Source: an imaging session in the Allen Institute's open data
# Five matching synapses and a reluctant branch in one visual cortex neuron

A cortical neuron receives thousands of excitatory inputs, and it is tempting to think of its firing as their average. The neuron described here was a poor likeness of the inputs that could be seen. Of 114 synapses watched while a mouse viewed a repeated film, five together predicted which moments of the film would make the cell fire about twice as well as all 114 summed. The other 109, summed, picked out those moments no better than chance.

Traffic in the other direction was uneven too. The cell's spikes spread back into most of its imaged dendrites, but the branch carrying the most recorded synapses usually received only a faint calcium signal. A handful of times in 25 minutes, that same branch lit up fully. All of this comes from one neuron in one mouse, so it shows what a cortical cell can do and leaves open how many do it.

## The cell and the experiment

Most excitatory synapses on a pyramidal neuron sit on spines, small protrusions of the dendrites. When a spike arrives in an axon, the terminal may release glutamate onto its spine. The dendrites combine the resulting currents, and the cell fires if they outweigh inhibition by enough. Each spike also travels backwards into the dendrites and can admit calcium, one of the signals by which a synapse learns that its neuron has fired.

This cell carried a green glutamate sensor, iGluSnFR4s, which reports release at individual synapses (Aggarwal and colleagues, Nature Methods, 2025), and a red calcium sensor, RCaMP3. Green therefore showed what arrived, and red showed what the cell did. A fast two-photon microscope (SLAP2) sampled two planes about 90 to 100 times a second, at nominal depths of 69 and 57 µm in visual cortex. The deeper plane cut through the cell body. Its position and spiny dendrites suggest a pyramidal neuron at the top of layer 2/3. The 114 release sites, called synapses here, lay along seven stretches of dendrite and were a small sample that favoured active inputs. Eight showed little or none of the cell's calcium and may belong to other neurons.

The mouse, a year-old wild-type male, was head-fixed on a running disc and had no task. It saw a five-minute film of "zebra noise", a shifting pattern of stripes, five times in succession. The film's images were not available, so a cell's preference here means which moments of the film excited it.

## Most inputs follow the film faintly, and one follows it closely

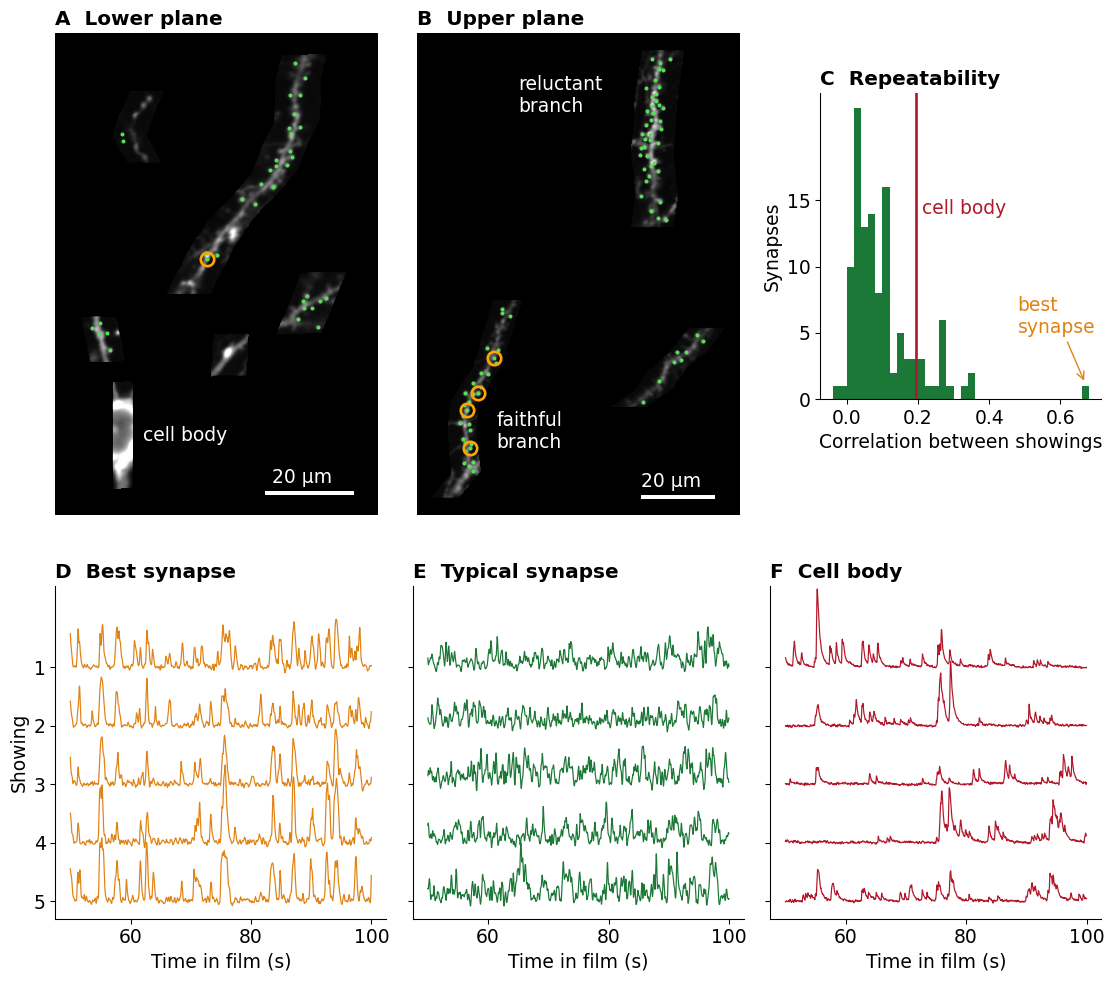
The cell body produced 870 calcium events, or 0.58 a second. About three quarters were small and similar in size, a brightening of roughly 45% that halved within 0.2 seconds. These were probably single spikes, though no electrode confirmed it. The largest bursts raised the signal by more than 400%.

Nearly all the inputs carried something about the film. At 98 of the 114 synapses, release repeated from one showing to the next more closely than chance allows. The repetition was usually faint. The median correlation between two showings, at a resolution of 0.2 seconds, was 0.07, and only 16 synapses exceeded 0.2. The cell body's calcium signal scored about 0.2.

One synapse scored 0.66, nearly twice the runner-up at 0.34. It answered the same moments on showing after showing (panel D above), far more dependably than the neuron it contacted. It was just as dependable when the mouse sat still, and the mouse's movements did not themselves repeat with the film.

Low repeatability has several likely sources. Presynaptic cells fire variably, terminals often fail to release, and a single spine yields few photons, so the true figures are higher than those measured. The exceptional synapse, which also gave the cleanest signal, probably combines a strongly driven axon with a terminal that seldom fails.

## Five synapses share the cell's preferences

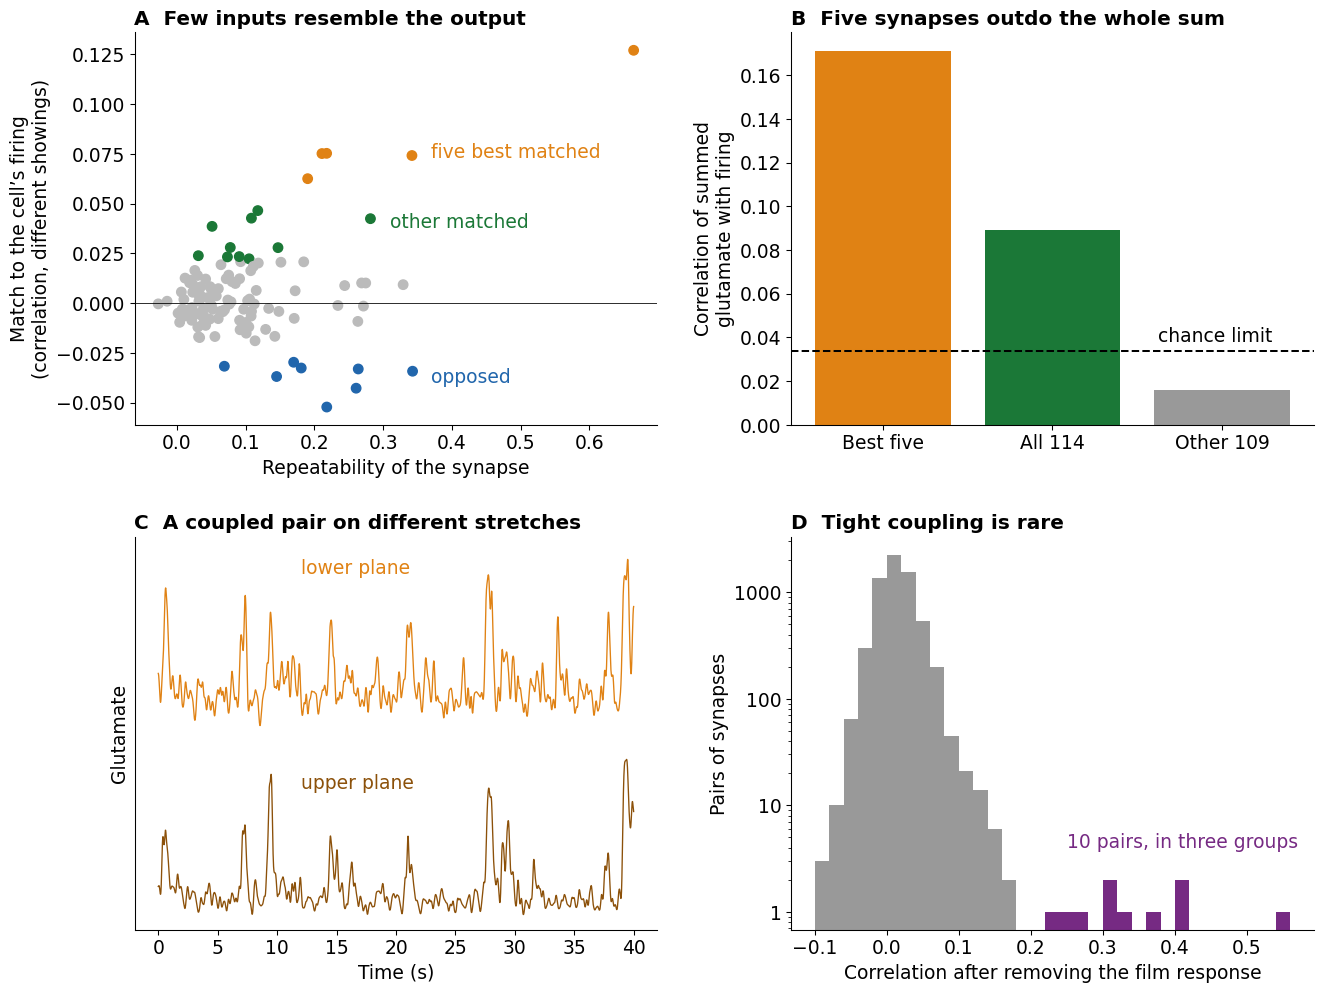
A synapse shares the cell's preferences if its release on one showing predicts the cell's firing on another. By that standard 15 synapses matched the cell. Eight were opposed to it, releasing less at the moments it favoured. The remaining 91 showed no clear relation. Fewer than one in each direction would be expected by chance.

The best match was the exceptionally repeatable synapse, and four others stood out behind it. These five, ringed in orange in the first figure, supplied 7% of the measured glutamate signal. Their summed release on four showings correlated with firing on the remaining one at 0.17 (panel B), on parts of the film that played no role in choosing them. The best synapse alone reached 0.14. That is modest, but the cell's own firing on the other four showings did little better, at 0.19. All 114 synapses summed reached 0.09. The other 109 reached 0.02, within the range of chance. They were not devoid of information, since a selected and weighted subset of them reached 0.12, but in a plain sum their preferences washed out.

The gap narrowed when release and firing came from the same showing: 0.16 for the five, 0.11 for all 114 and 0.07 for the other 109. That last figure exceeds chance, though it partly reflects movement and possibly red calcium light, which leaks into the green signal. Such leakage does not explain the five. They remained the top five when their release was counted only at times when the cell body was silent.

Even the best input did not command the cell. Of its 211 largest release peaks, 45% fell within a quarter of a second of an event at the cell body, against 23% by chance. Those peaks accompanied only 15% of the cell's events. Nor did the cell wait for a surge across the visible inputs: summed glutamate rose only about 7% as a typical event began, well inside its ordinary fluctuations of about 20%.

Other work has found that, in mouse visual cortex, a few strong connections from similarly responding neurons provide much of a cell's tuned excitation (Cossell and colleagues, Nature, 2015). In ferrets, preference instead follows the number of synapses a stimulus activates (Scholl and colleagues, Nature, 2021). This neuron fits the idea of a matched minority within a diverse majority. It cannot settle strength against number, because glutamate release does not reveal the current a synapse delivers. The five are probably a sample of a much larger matched set on dendrites that were out of view.

## A few distant synapses behave like twins

Apart from their responses to the film, most pairs of inputs were close to independent. Among 6,364 pairs separated by more than 2.5 µm, the median correlation of the leftover fluctuations was 0.01. Ten pairs stood apart, with values from 0.22 to 0.54 (panel D above). They involved nine synapses in three groups.

One group was a pair 20 µm apart that lay beside a branch but shared none of its calcium, and so may belong to another cell. Another comprised four sites within 8 µm of each other and a fifth about 70 µm away on a different stretch. The third was a pair with one member in each plane, and both were among the five synapses that best matched the cell. Those five may therefore represent only four independent sources.

The tight couplings persisted in every showing and while the mouse was still. Glutamate spreading between neighbours could explain the closest sites, but it cannot cross 70 µm. The pair in separate planes was not one structure seen twice: the planes were 12 µm apart, and other synapses on those two stretches were essentially uncorrelated.

The simplest explanation is that one axon makes more than one of the contacts, with each terminal releasing on only some of its spikes. Electron microscopy shows such double connections between layer 2/3 pyramidal cells, with a median of 46.5 µm between the two synapses (Dorkenwald and colleagues, eLife, 2022). Separate presynaptic neurons that fire together would look much the same, so the shared axon remains an inference. It is least secure for the group of five, whose shared swings lasted about half a second, roughly twice as long as those of the pairs.

## Position on the dendrite says little about preference

Four of the five best-matched synapses lay within 26 µm of each other on one branch, which held 30 of the 114 sites. Chance would put that many on this branch about 2% of the time, and they lifted its average match above the rest of the tree's. Yet it was not devoted to the cell's preferred stimulus, for its typical synapse matched the cell no better than those elsewhere.

Across the tree there was only a slight order. On a scale where 1 means identical film preferences after allowing for noise, synapses on the same stretch averaged 0.03 to 0.05, depending on how many faint ones were included, and those on different stretches about 0.01. That difference was unlikely to be chance (p = 0.001 to 0.04), though it became marginal without the twins. Within a stretch, synapses 2 to 10 µm apart were no more alike than randomly chosen ones. Only sites closer than 2 µm were clearly more similar, at 0.24, and at that distance shared light or shared glutamate is a sufficient explanation.

Local clustering of spines with related receptive fields has been reported in mouse visual cortex (Iacaruso and colleagues, Nature, 2017). Here, any general clustering was too weak or too fine to detect. A branch may draw a small bias from the axons that happen to pass near it, while its individual spines still listen to very different cells.

## Movement reaches different synapses at different times

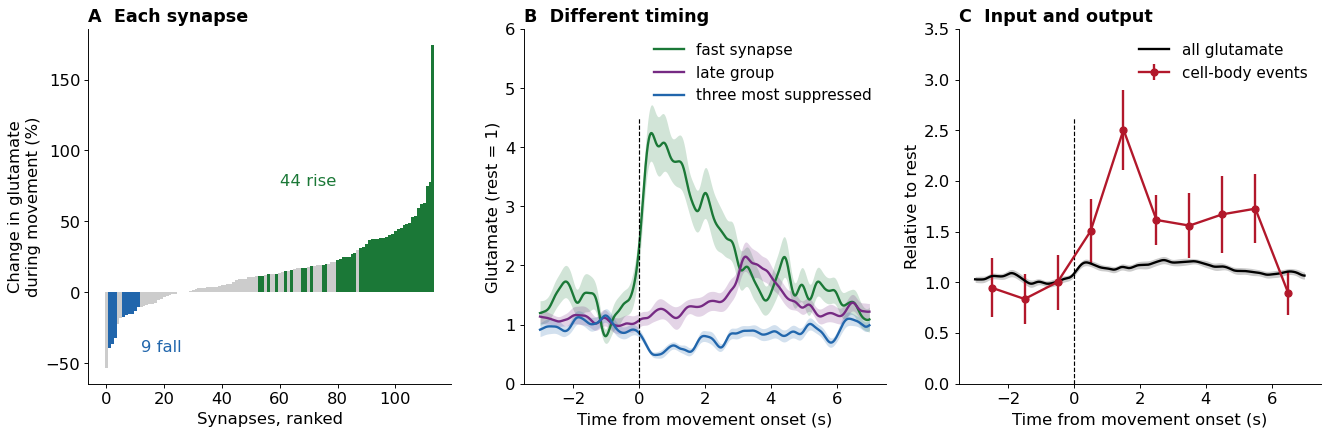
The mouse mostly sat. It moved in 49 bouts with a median length of 3.7 seconds, filling 16% of the session. These were short spells of stepping and rocking the disc back and forth, with no sustained running.

The cell's event rate rose from 0.50 a second at rest to 0.93 during movement, and it rose in all five showings. When identical moments of the film were compared, the rate increased by 72% while the summed glutamate signal above baseline increased by only 14%. That small average concealed large differences: 44 synapses released more, nine released less, and 61 showed no clear change. Both signs occurred on the same branches. The pattern held between the two halves of the session (correlation 0.76) and was almost unchanged after allowing for displacement of the tissue.

Synapses also had their own timing. The most strongly affected one quadrupled its signal at the start of a bout, reaching half its peak about 0.1 seconds after the disc began to turn. The coupled group of five sites described above barely responded in the first second. It then doubled its release, peaking 3.3 seconds after onset, and it peaked at a similar delay in short and long bouts. Across all synapses, the tendency to be early or late was reproducible between separate sets of bouts (correlation 0.54, against a chance limit of 0.18). Nothing clearly anticipated the act. In the half second before 36 well-isolated onsets, no synapse's release rose significantly, and the cell fired near its resting rate.

Movement did not detectably enlarge the film responses of the 23 most repeatable synapses. It seemed mainly to add release on top of them. A spike threshold could turn that small addition into a large change in firing. Changes in inhibition, which was invisible here, could also contribute, since locomotion is known to recruit several classes of interneuron in this area (Pakan and colleagues, eLife, 2016). A reasonable guess is that the fast inputs report the movement and the late ones follow a slower wave of arousal. Without pupil or eye measurements, movement, arousal and shifts of gaze cannot be separated.

## One branch usually gets little calcium from the cell's spikes

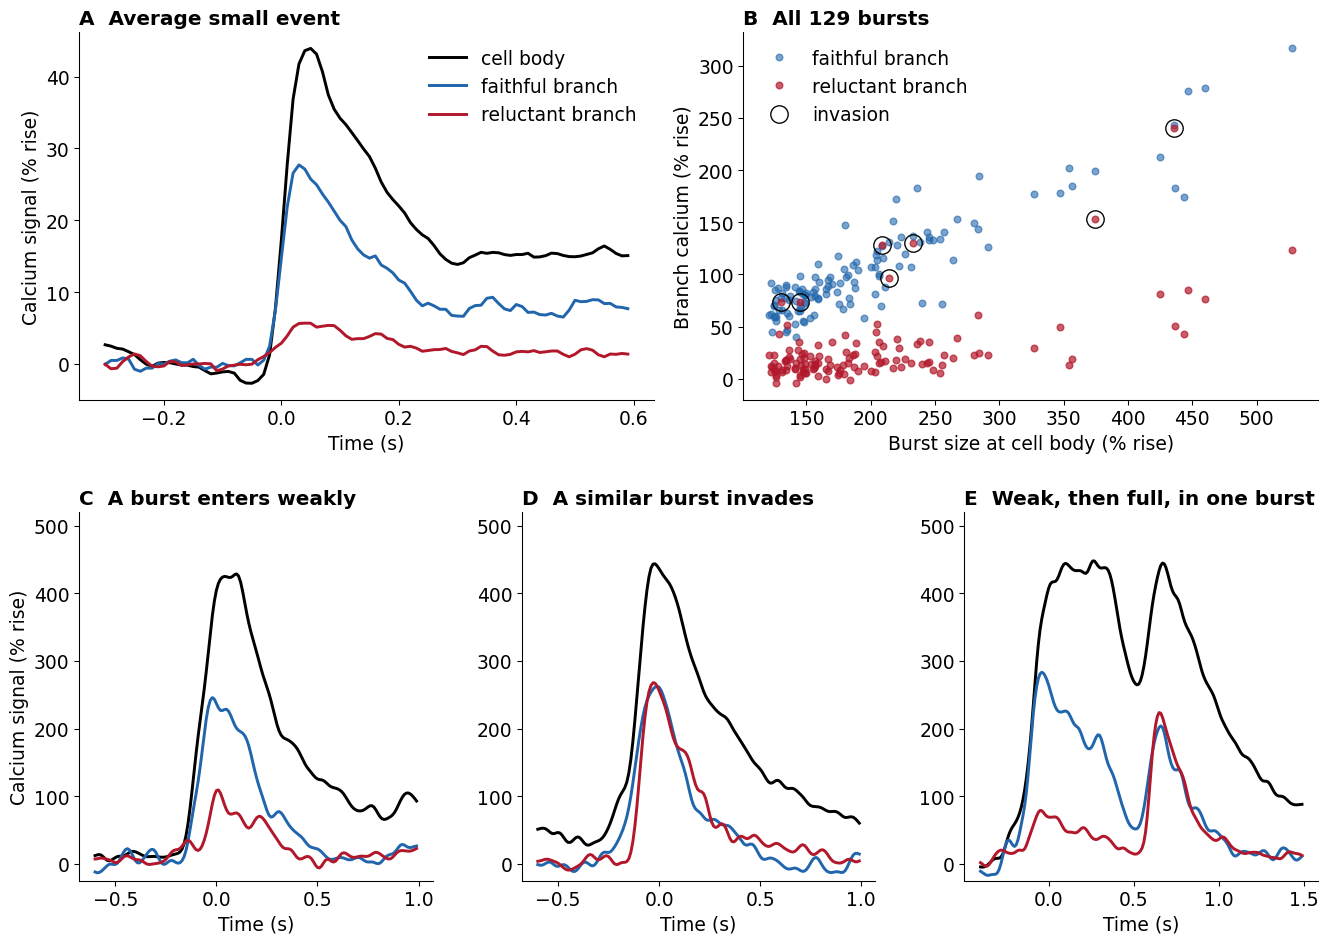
Large calcium signals in the dendrites almost always accompanied firing. Of 755 large transients counted across six stretches, only ten lacked a detected event at the cell body. There was little sign of whole branches acting alone.

The branches differed greatly in how much of each spike they registered. A small event raised calcium fluorescence by 11 to 30% in five of the stretches, averaged over its first tenth of a second or so. One of these, the "faithful" branch in the figures, rose by 23% and tracked the size of bursts closely (correlation 0.90). It was also the branch that held four of the five matched synapses. The sixth stretch, about 45 µm long with 40 synapses on or beside it, rose by only 5%. Even during bursts, this "reluctant" branch typically showed a fifth of the faithful branch's signal.

In seven of 129 bursts, however, it responded with roughly 70 to 100% of the faithful branch's signal, along its whole imaged length. The branch therefore had both the sensor and the capacity for a large response. Burst size alone did not decide the matter. The session's largest burst failed to invade fully, while two of the smaller bursts succeeded. Panels C and D show two bursts of similar size that raised the branch's signal by about 100% and about 250%. An eighth invasion came late in a long burst whose first peak, 0.7 seconds earlier, had entered only weakly (panel E).

The invasions may have had a visual trigger. Four of the seven formed two pairs, each pair falling at the same moment of the film, to within a quarter of a second, on different showings. Seven bursts drawn at random coincide that well less than 1% of the time, although this pattern was noticed after the fact, and each moment also drew a burst that failed to invade. Most invasions came while the mouse was still.

In brain slices, spikes fail to admit calcium in particular branches of layer 2/3 cells, because the spike is smaller there even though calcium channels are present (Landau and colleagues, eLife, 2022). The reluctant branch may be such a branch in an awake animal. It may also simply lie farthest along the tree, since spikes shrink with distance and its path to the cell body was not traced. A spike that arrives just too small could be tipped into a full response by local excitation or a lapse in local inhibition. The evidence for local excitation was inconclusive. More glutamate on the branch just before a burst went with a somewhat larger calcium response, but the correlation fell from 0.33 to between 0.14 and 0.23 after allowing for leakage between the colours. The seven invasions were not preceded by significantly more glutamate than other bursts.

## The inputs are busy before the film begins

Only ten seconds were recorded before the film, and the mouse moved for much of that time, so they offer just a glimpse. The cell body produced no events, although summed glutamate stood at 93% of its later average. That figure was about 80% after allowing for the sensor's greater brightness early in the session, and about 70% in the three seconds when the mouse sat still. The best-matched synapse, by contrast, was below a third of its average.

About 0.1 seconds after the film appeared, glutamate began to climb. It averaged 141% of its usual level over the first ten seconds, and the cell produced 12 events. When the same opening passage came round again without a break, it drew only 92 to 101%. The brighter sensor explains part of that difference, as does movement, which filled most of the first passage. The rest was probably a response to the abrupt start, through unadapted visual pathways, arousal or both.

## What this neuron suggests

In this cell, the glutamate summed over the visible synapses said little about which moments of the film would bring spikes. That information was clearest in a small minority of inputs, and firing was more likely overall during movement. The spikes then returned a strong calcium signal to some branches and a weak one to another.

One speculation joins these observations. If synapses are kept or strengthened when their release coincides with spike-driven calcium, then a faithful branch could gradually collect inputs that agree with the cell, while a reluctant one would get such instruction only on rare occasions. The idea is prompted by finding four of the five matched synapses on the faithful branch and none on the reluctant one. But the faithful branch also held many unmatched synapses, the reluctant one held a few weakly matched ones, and no learning was measured. Testing it would take many branches in many cells, followed over days.

